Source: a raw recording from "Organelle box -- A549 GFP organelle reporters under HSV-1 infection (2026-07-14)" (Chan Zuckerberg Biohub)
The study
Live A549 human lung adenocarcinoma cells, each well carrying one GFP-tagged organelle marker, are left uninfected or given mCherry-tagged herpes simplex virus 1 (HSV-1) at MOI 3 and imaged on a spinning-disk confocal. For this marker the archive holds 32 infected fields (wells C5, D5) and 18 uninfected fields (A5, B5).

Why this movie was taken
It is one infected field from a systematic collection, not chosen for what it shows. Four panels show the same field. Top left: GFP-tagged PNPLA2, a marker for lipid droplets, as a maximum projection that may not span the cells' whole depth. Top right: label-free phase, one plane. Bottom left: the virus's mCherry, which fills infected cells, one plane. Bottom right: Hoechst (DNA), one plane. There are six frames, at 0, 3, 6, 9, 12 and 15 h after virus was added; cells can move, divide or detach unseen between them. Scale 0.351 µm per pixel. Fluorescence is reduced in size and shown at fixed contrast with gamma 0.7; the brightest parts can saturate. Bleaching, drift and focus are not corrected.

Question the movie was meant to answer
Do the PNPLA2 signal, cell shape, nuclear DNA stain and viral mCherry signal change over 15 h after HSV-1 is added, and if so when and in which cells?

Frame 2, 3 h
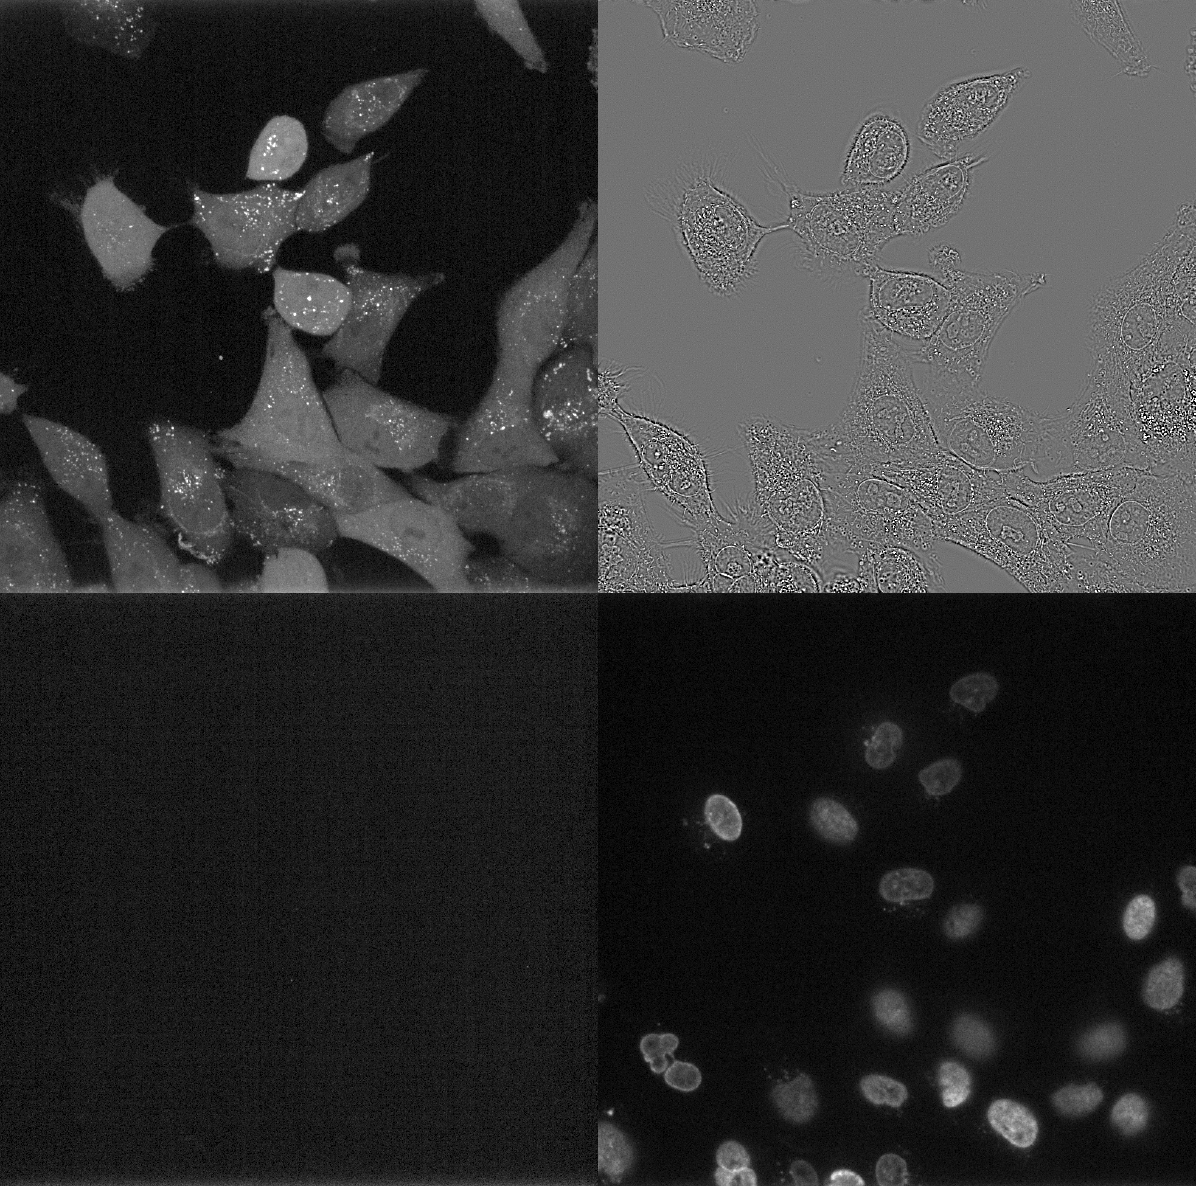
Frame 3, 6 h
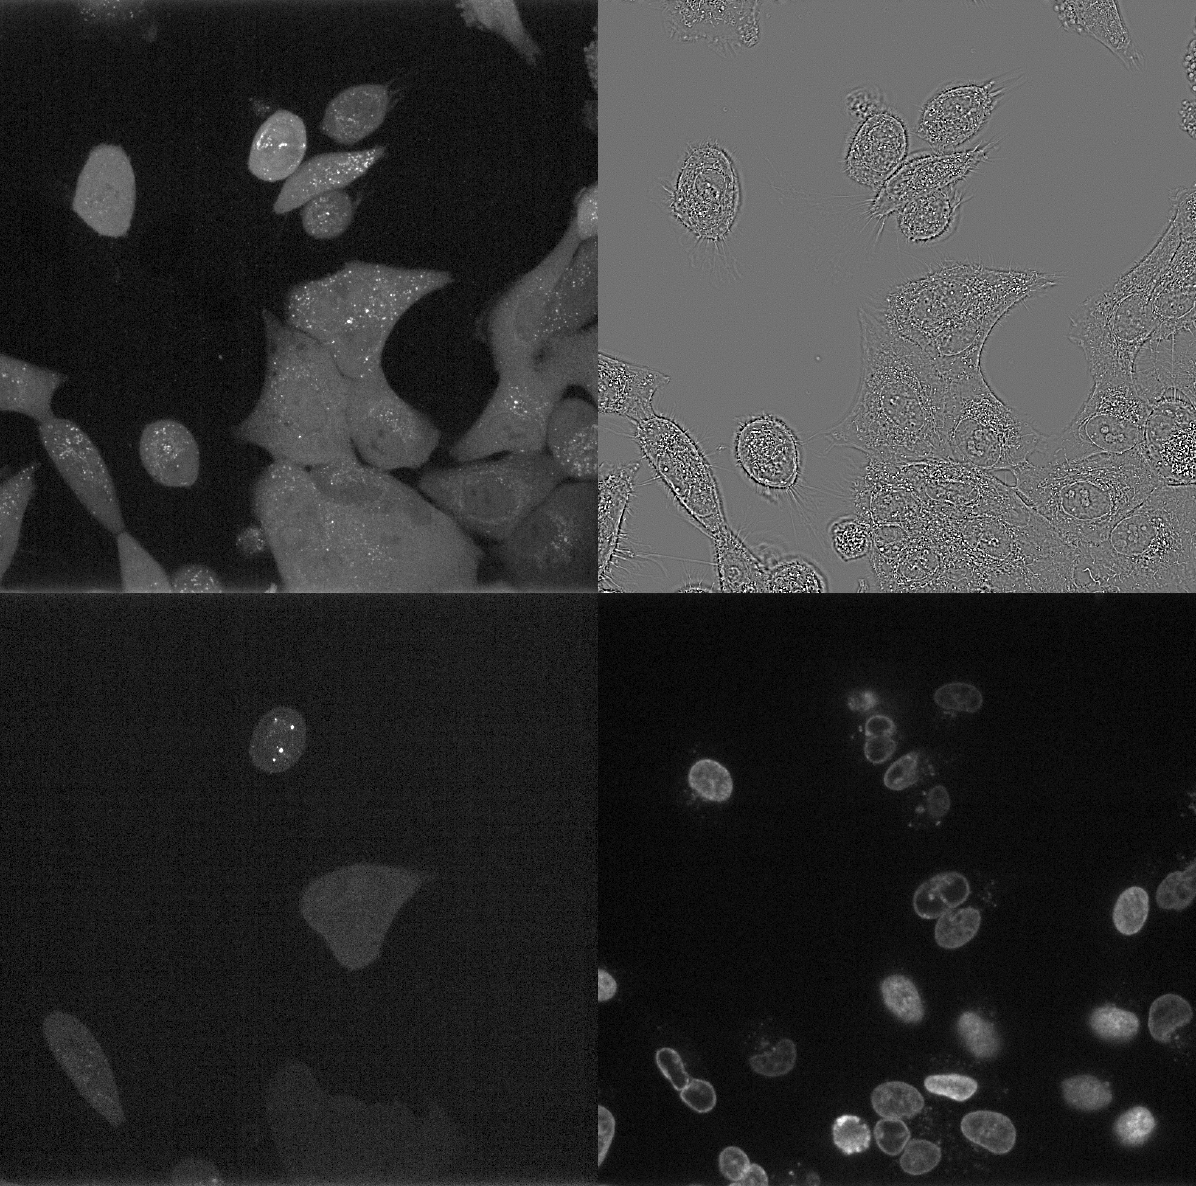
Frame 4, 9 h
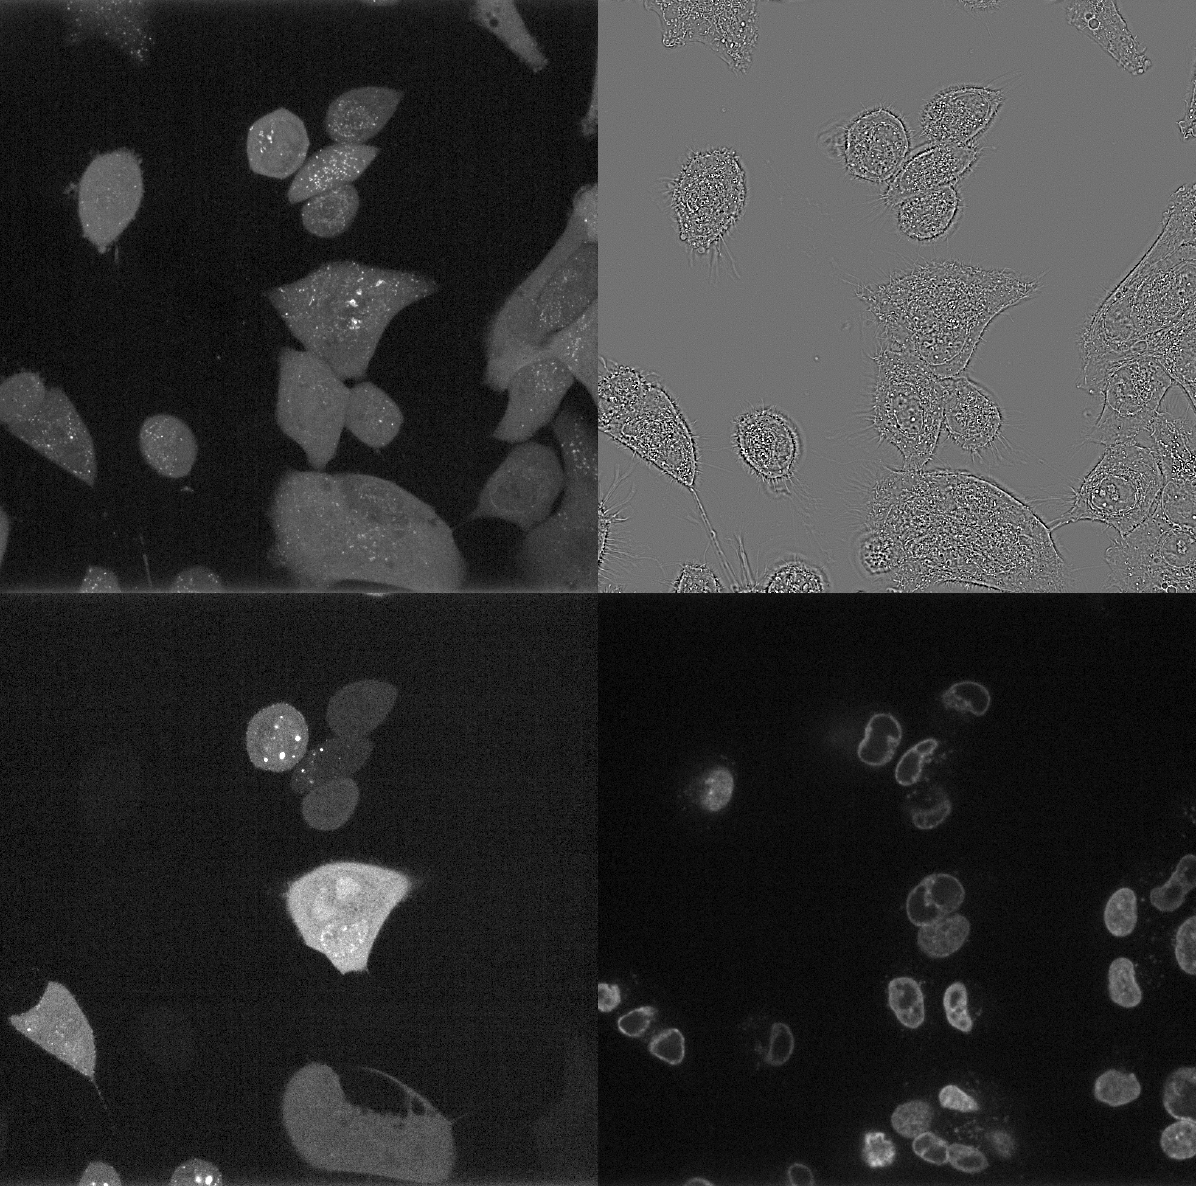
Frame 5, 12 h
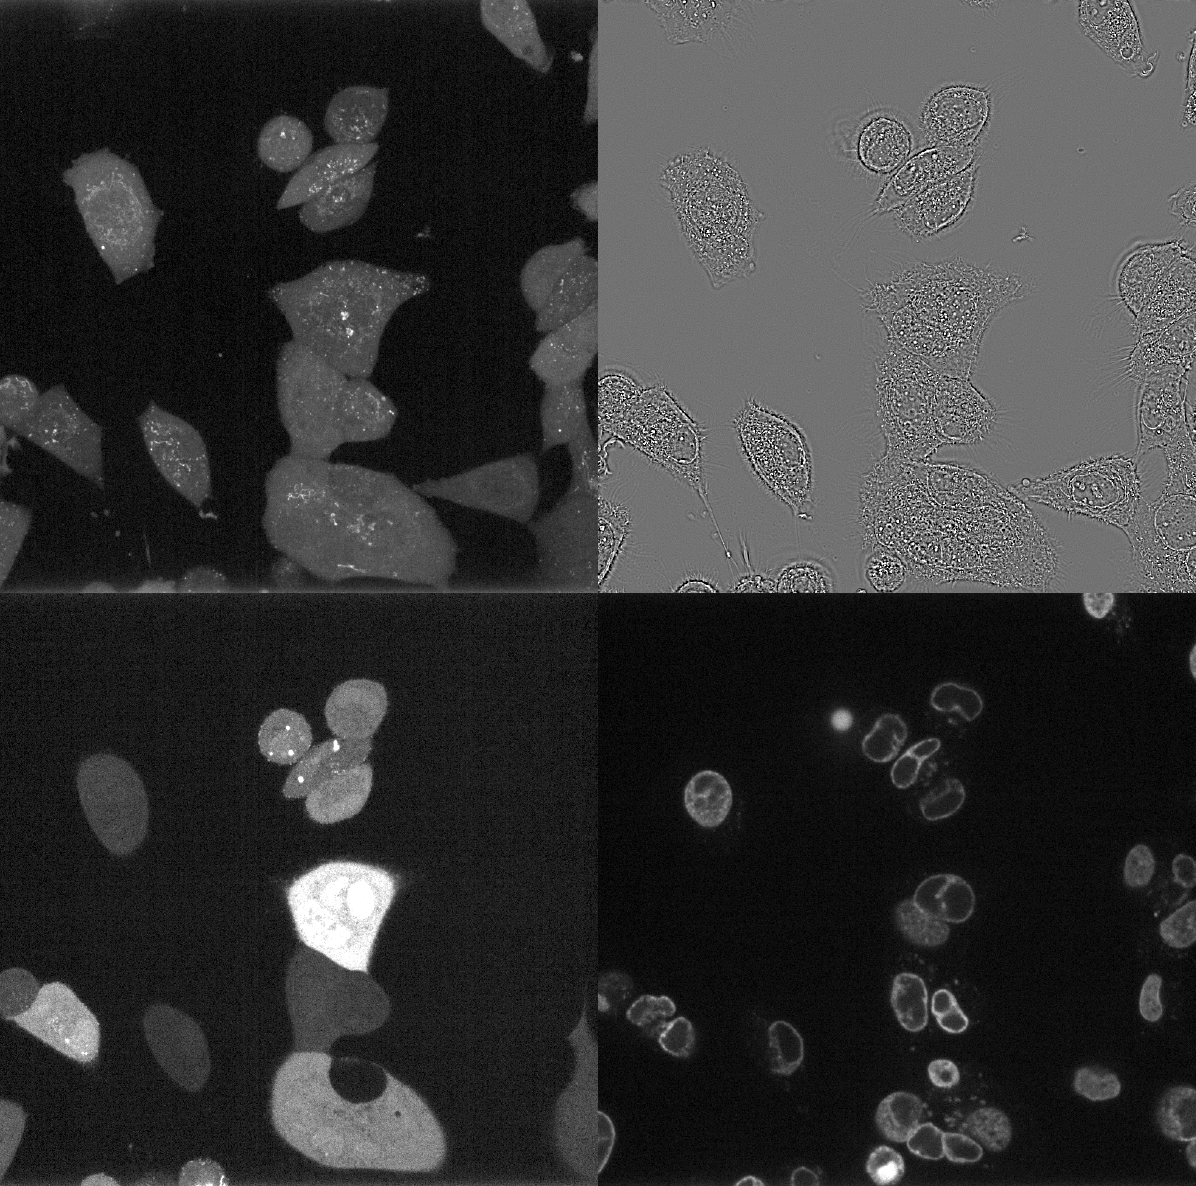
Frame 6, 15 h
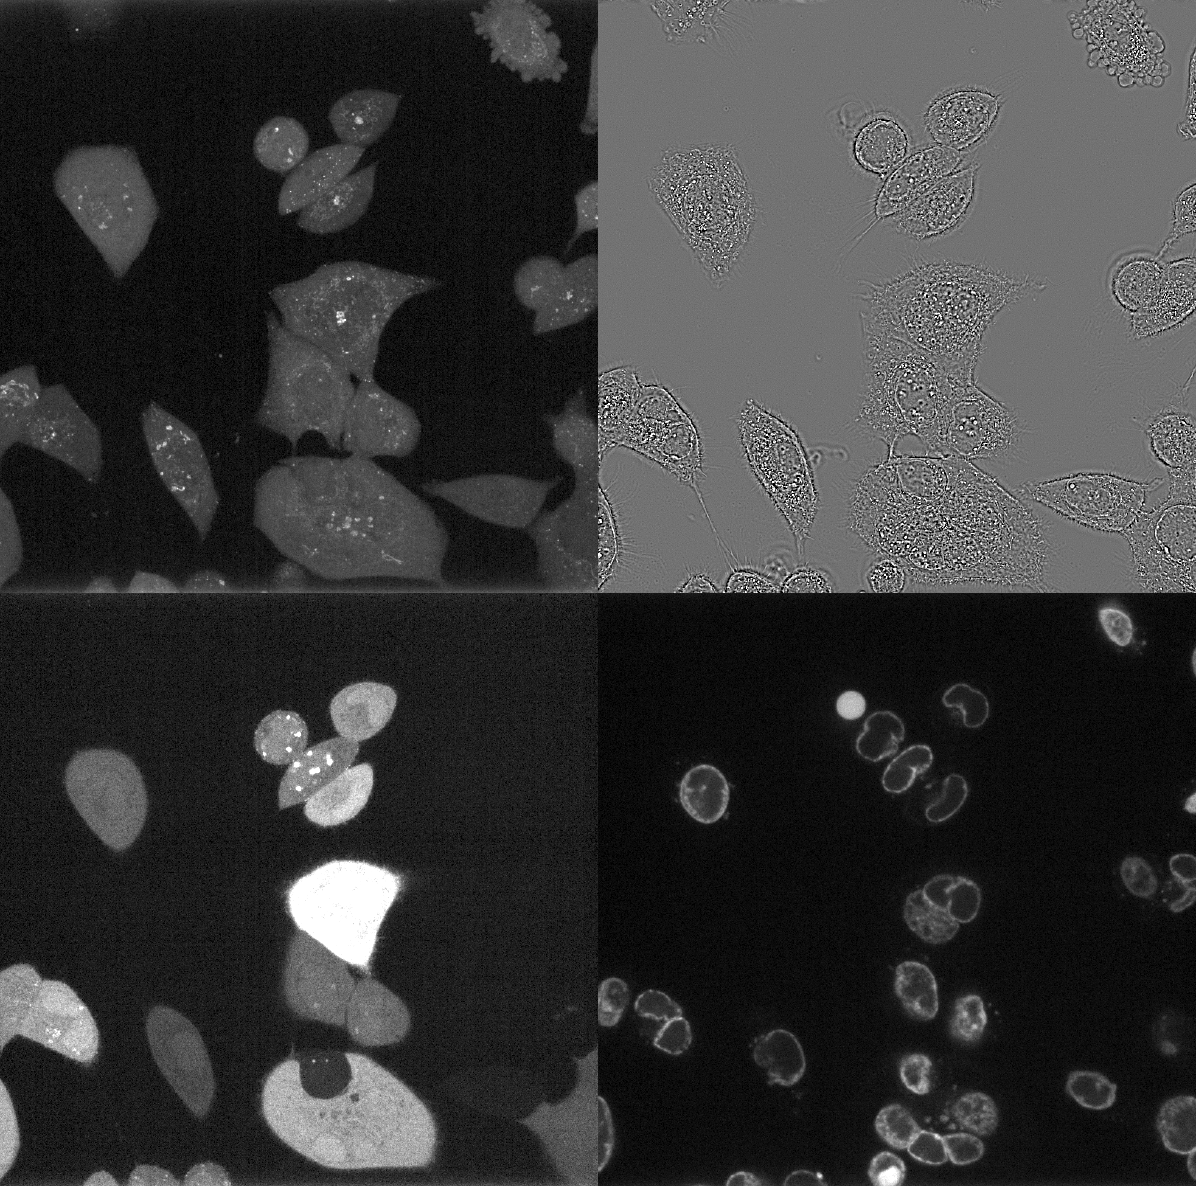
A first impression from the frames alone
PNPLA2 passes through nets and strands before sitting in coarse bodies. Seen: both cells have few puncta at 9 h. At 12 h PNPLA2 forms a net around the nucleus of one and curved strands in the other, and by 15 h mainly coarser bodies. Per the notes, two other infected fields show similar threads, whereas uninfected cells have dots over haze. Known: PNPLA2 reaches droplets through ER-linked trafficking, and droplets can line up on microtubules or ER. Inference: infection may move the lipase onto ER, start new small droplets along ER tubules that later merge, or impose new transport of droplets. The shift coincides with re-spreading and rising mCherry.

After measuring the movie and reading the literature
Fat-droplet enzyme forms threads in herpes-infected cells
In four filmed fields of lung cells infected with herpes simplex virus, a tagged fat-digesting enzyme that normally sits in dots formed bright winding threads in at least 18 cells, and in 6 of the 14 of these that could be followed further the threads were gone 3 hours later; what the threads are is unknown.

Three tests that would name the threads could not be run: organelle markers, raw z-stacks and untagged infected cells. The one identity test available, matching threads to Hoechst spots and phase, was uninformative. What follows is therefore a shape change, without a mechanism.

PNPLA2 (ATGL) begins triglyceride breakdown and normally shows here as dots over haze. In 2 of 2 cells named by the first reader, dots at 9 h became a net or strands at 12 h: the longest continuous object went from 10 to 44 to 11 px in one cell and from 19 to 67 to 24 px in the other, at 9, 12 and 15 h. Haze fell smoothly, so bleaching or display scaling does not explain the peak. The claimed ending in coarse bodies held in 1 of 2.

I found 18 thread cells in four infected fields, of roughly 127 nuclei. Fourteen had a later frame, and in 6 of these the threads were clearly gone 3 h later; in 8 they were weaker, partly kept or ambiguous. Fifteen of 18 appeared between the first detectable mCherry frame and two frames after; one came before it, one three frames after, one was unclear. This is a loose link to infection stage.

Unlabelled crops were called threads in 20 of 48 late infected (17 cells), 0 of 24 early infected and 3 of 48 uninfected (2 cells) cases. Against this, I had seen the movies first, crops share cells, uninfected fields are denser, and scaling by the number of detector hits narrows the gap to about 34 against 15. Automatic counts did not separate the groups at all, and one infected cell had short strands at 6 h. Many uninfected cells also show a dim perinuclear reticulum, so infection may brighten an existing network rather than create one.

Could the maximum projection have made it? It could join stacked dots in rounded infected cells, and may explain the shorter strands. It fits poorly the smooth nets in field_C_5_4, one in a compact cell beside a neighbour that keeps dots and gone 3 h later. This is by eye only.

The nearest paper I opened, PMC9262197, shows mitochondria elongating into networks and droplets enlarging transiently in HSV-1-infected fibroblasts; PMC11045090 and PMC7948757 agree on mitochondria. PNPLA2 also passes through ER exit sites (PMC3138737). Mitochondria or ER therefore lead, about 50% together. What is left as new is PNPLA2-GFP in threads and their loss in some cells; my searches found no report of it. Relocation, new droplets on ER and later merging are untested.

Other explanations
1. Endosome, Golgi/ERGIC or autophagic tubules: PNPLA2 route includes ERGIC-53, HSV-1 fragments the Golgi. No marker. About 20%.
2. Cytoskeleton or droplets lined along it: best for the single D_5_6 cell with long parallel needles at 15 h, maybe a different structure. About 13%.
3. Maximum projection, focus or shape: infected cells round up, so more depth is merged and stacked dots could join into lines. Fits short strands, the 2 dotted cases and D_5_3. Fits poorly the smooth nets of C_5_4, one in a compact cell beside a neighbour keeping dots, and gone 3 h later at similar shape. Untested on raw stacks. About 10%.
4. Autofluorescence or tag artefact: no untagged control. About 7%.
5. First reader's chain (new droplets on ER that merge): untested; coarse bodies followed in 1 of 2 cells. Re-spreading as cause is not required, since some thread cells are compact.

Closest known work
Nearest, opened (passages): PMC9262197, cryo soft X-ray tomography of HSV-1-infected fibroblasts: mitochondria elongate and branch into networks, lipid droplets enlarge transiently. Same: infection-linked networks and a droplet change. Differs: no PNPLA2, frozen cells, network increases late. Left as new: PNPLA2-GFP signal itself in threads, and their loss within 3 h in 6 of 14 cells.
PMC11045090 (opened, passages): thin elongated perinuclear mitochondria at 8-12 h, more ER-mitochondria contacts; no PNPLA2.
PMC7948757 (opened, passages): timestamp HSV-1, MOI 3; mitochondria, microtubules and early endosomes gather at the Golgi at the early-to-late transition, later elongated mitochondrial networks; no lipase.
PMC3138737 (opened, passages): ATGL delivery to droplets by GBF1/COPI, held at ER exit sites when blocked; uninfected, not threads.
PMC9366835 (opened, passages): organelle contacts in HCMV and HSV-1; no ATGL/PNPLA2 passage returned.
PMC13585023 (opened, no match to my terms); PMC3669214 (opened, terms matched only references).
Not opened: PMC8280141 (early transient droplet rise in viral infection), PMC7316345 (ATGL in hepatitis C assembly).

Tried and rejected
Automatic thread counters (median-background objects; Hessian ridges) did not separate infected from uninfected fields; for example ridge length per 1e5 px was 20-130 in main at 9-15 h but 473 in uninfected A_5_1 at 0 h. They pick up dot chains and edges, so they count neither for nor strongly against. Shift-controlled correlation with Hoechst spots and phase: scattered peaks, controls alike. A sharp mCherry clock: rejected, spread -1 to +3 frames. Persistent coiled debris in C_5_4 was excluded. Per-cell fraction with threads in uninfected cells was not measured cell by cell.

